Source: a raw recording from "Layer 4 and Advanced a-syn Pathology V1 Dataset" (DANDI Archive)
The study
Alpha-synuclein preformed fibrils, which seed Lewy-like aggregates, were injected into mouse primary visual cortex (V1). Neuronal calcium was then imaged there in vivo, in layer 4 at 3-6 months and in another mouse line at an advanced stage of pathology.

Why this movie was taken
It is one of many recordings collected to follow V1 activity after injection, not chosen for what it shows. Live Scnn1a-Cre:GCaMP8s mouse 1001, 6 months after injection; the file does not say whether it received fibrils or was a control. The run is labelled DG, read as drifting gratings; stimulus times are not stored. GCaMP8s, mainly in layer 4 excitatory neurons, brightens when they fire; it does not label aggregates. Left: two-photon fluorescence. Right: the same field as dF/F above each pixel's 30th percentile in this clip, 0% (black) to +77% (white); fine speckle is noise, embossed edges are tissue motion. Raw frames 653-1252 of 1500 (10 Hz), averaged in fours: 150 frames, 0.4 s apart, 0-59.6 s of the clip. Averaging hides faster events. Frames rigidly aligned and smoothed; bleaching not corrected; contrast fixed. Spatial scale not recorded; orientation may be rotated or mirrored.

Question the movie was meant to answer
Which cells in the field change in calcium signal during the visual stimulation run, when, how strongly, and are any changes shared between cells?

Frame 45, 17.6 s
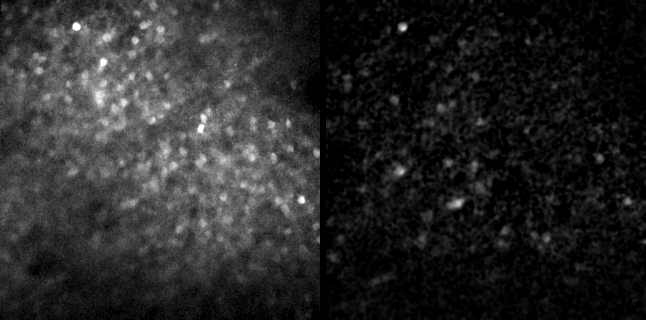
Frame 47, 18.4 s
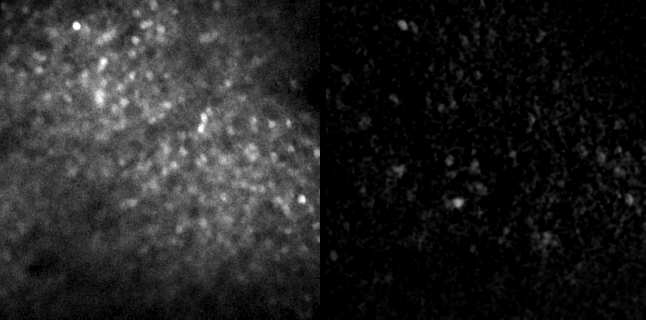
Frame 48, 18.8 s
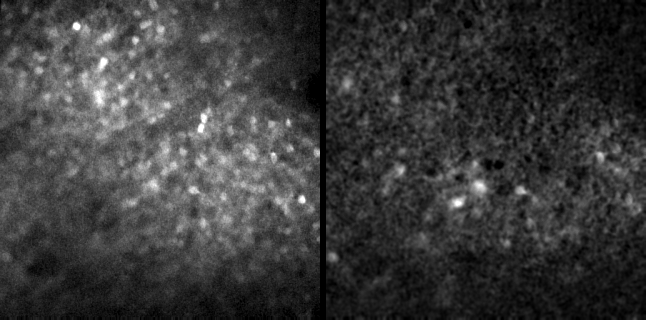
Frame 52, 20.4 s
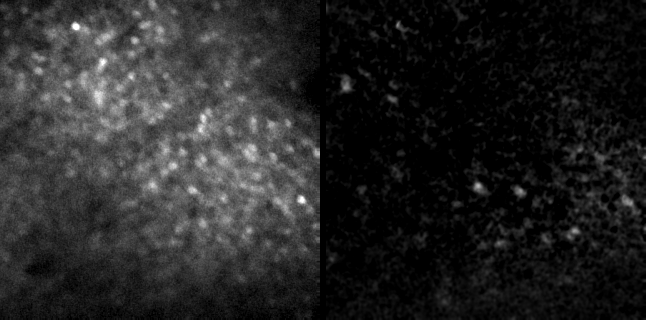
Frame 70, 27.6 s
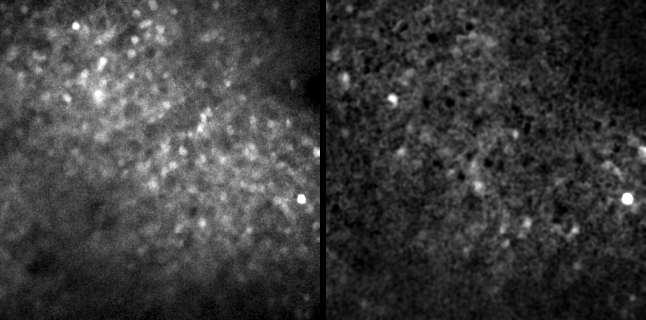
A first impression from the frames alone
Neighbouring central cells appear to swap between two constellations at about 28 s. Seen: matching positions by eye across close-ups, one set (a soma just beside the adjacent pair and one below it) recurs from 11.6 to 27.6 s. Meanwhile both pair members are dark holes in the raised background at 13.6, 15.2, 18.8 and 27.2 s. From about 28.8-30.4 s the relation reverses: the pair and several nearby somata are raised to about 45 s, while the earlier set is hardly visible. The notes describe the dark spots and the active pair separately and do not say they are the same two cells. Inference: this could be a slow switch between competing layer 4 ensembles, lasting much longer than GCaMP8s decay. The strongest alternative is a small, slow axial shift that brings one set into focus as the other leaves.

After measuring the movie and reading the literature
Two mixed cell groups brighten in turn, once
In this patch of mouse visual cortex one group of cells is bright in bouts from about 11 to 28 seconds and a different, intermingled group is then raised until about 45 seconds, but this handover is seen once in one recording, and neither a contest between the groups nor a small shift in focus has been shown or fully ruled out.

The movie follows layer 4 excitatory cells in the visual cortex of a live mouse. The first reader saw two groups of central cells exchange places at about 28 s and proposed a slow switch between competing ensembles.

What could not be tested comes first. Without a z-stack, stimulus times or the other 900 raw frames, cause is open, and one test went partly against my reading: weak structure far from the centre follows the handover (r = 0.91), within every epoch, and still at 0.73 under the strictest masking. A small focus shift or weak, out-of-focus activity would both do this.

The handover itself is seen, once in one movie. All six early ROIs fall and all eight late ROIs rise relative to local neuropil, though they were picked from those epochs. Among 244 spots picked without regard to activity, 38 change by more than 10% at 28 s, against 11 to 20 in three comparison splits; 13 of 47 central spots do so, against 3 to 5. It is field-wide and denser in the centre, with rising and falling cells mixed. It is not a clean switch: early cells have separate bouts, and late cells reach half-rise between 28.4 and 34.8 s.

The black holes come from the display baseline. At the four named frames neither pair cell is below its own quiet level, but P2 rises less than the surrounding neuropil, and both are at their lowest of the clip relative to neuropil between 11 and 28 s.

Competition is not supported. The sets cross once, and their correlation (-0.53) is inside the time-shift null. After 11 s it is +0.36, -0.10 and +0.07 within epochs, and the early set does not return when the late one fades. In its favour, 7 of 8 late ROIs are lowest just when the early set is active, and shared change exceeds chance in all six movies. Hence low, not zero.

I favour ordinary turnover of active cells (about 62%) over focus drift (about 27%): the traces have individual courses, 206 of 244 spots change less than 10%, and visible motion events do not exchange the sets. Comparable turnover occurs in three of five other movies, one possibly through motion. Spiking is inferred.

The nearest paper opened, PMC11015011, reports opposite-going groups in layer 2/3 under gratings, repeated and much faster. What is left as new is one slow layer 4 example of unproven cause. Nothing ties it to fibrils; treatment is not recorded, no paper for the dataset was found, and the same cells could not be found elsewhere.

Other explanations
AXIAL DRIFT causing much of it: about 27%. For: the second component of low-activity pixels away from the centre tracks the swap at r = 0.91, within every epoch (0.85, 0.89, 0.68, 0.47), and still 0.88, 0.86 and 0.73 as masking of active pixels is tightened. The first reader's refutation test (swap follows slow shape changes in silent cells) is therefore partly met. Against: with the first component it explains only 0.11-0.72 of each ROI's variance; the first component, which jumps at 10.0, 30.4 and 39.2 s, has r = 0.07 with the swap; onsets are staggered. Weak or out-of-focus activity could give the same second component: that is inference, untested.
COMPETING ENSEMBLES: about 8%. For: 7 of 8 late ROIs (not B4) are at their lowest exactly while the early set is active, 11-28 s. Against: one crossing; correlation inside the null; no anticorrelation in the three epochs after 11 s; the early set does not return when the late set fades; B4 correlates positively with 5 of 6 early ROIs.
LATERAL MOTION, BLEACHING, SPLICE: about 3%. Residual shift SD 0.3 px, flat mean, no duplicate frame.
PROCESSING: the right panel's baseline creates the black holes. Averaging in fours, alignment and 0.5 px smoothing cannot create a 15 s handover, which is present in the left panel too. Excerpting 600 of 1500 frames can make a recurring pattern look like one event, or a chance one look special.

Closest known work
PMC11015011 (opened at passages), nearest: in mouse V1 layer 2/3 under drifting gratings one set of neurons is activated while another is inactivated, within about 0.4 s, with ensemble responses near 1.6 s. Same: two groups in one V1 field going opposite ways. Differs: layer, repeated and stimulus-linked, far faster, no fibrils. Left as new: only one slow layer 4 example of unproven cause.
PMC7318612 (opened at passages): z-motion changes ROI intensity, somata little affected by a few microns. Same: artefact rival. Differs: synaptic imaging, vessel reference.
PMC8376248 (abstract only): V1 layer 2/3 ensembles, some lasting weeks, some transient. Same: coactive groups. Differs: layer and timescale.
PMC8643497 (abstract only): cortical dysfunction after striatal fibril seeding. Same: synuclein, cortex in vivo. Differs: injection site; the abstract seen mentions no swap.

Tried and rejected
Whole-clip set correlation (-0.53) as evidence of competition: inside the shift null. Calling the dark holes purely a baseline effect: narrowed, because the pair is also at its lowest relative to neuropil then. Calling the second far component simply activity: dropped to untested inference, because stricter masks weaken but do not remove its link to the swap. Calling the change not local: narrowed, because it is denser centrally. Spatial segregation of risers and fallers: none in the main movie; one other (rec_16239026) had fewer same-sign neighbours than its null (0.30, lower 5% 0.34). Field matching: six flips/rotations, no scaling, no match.

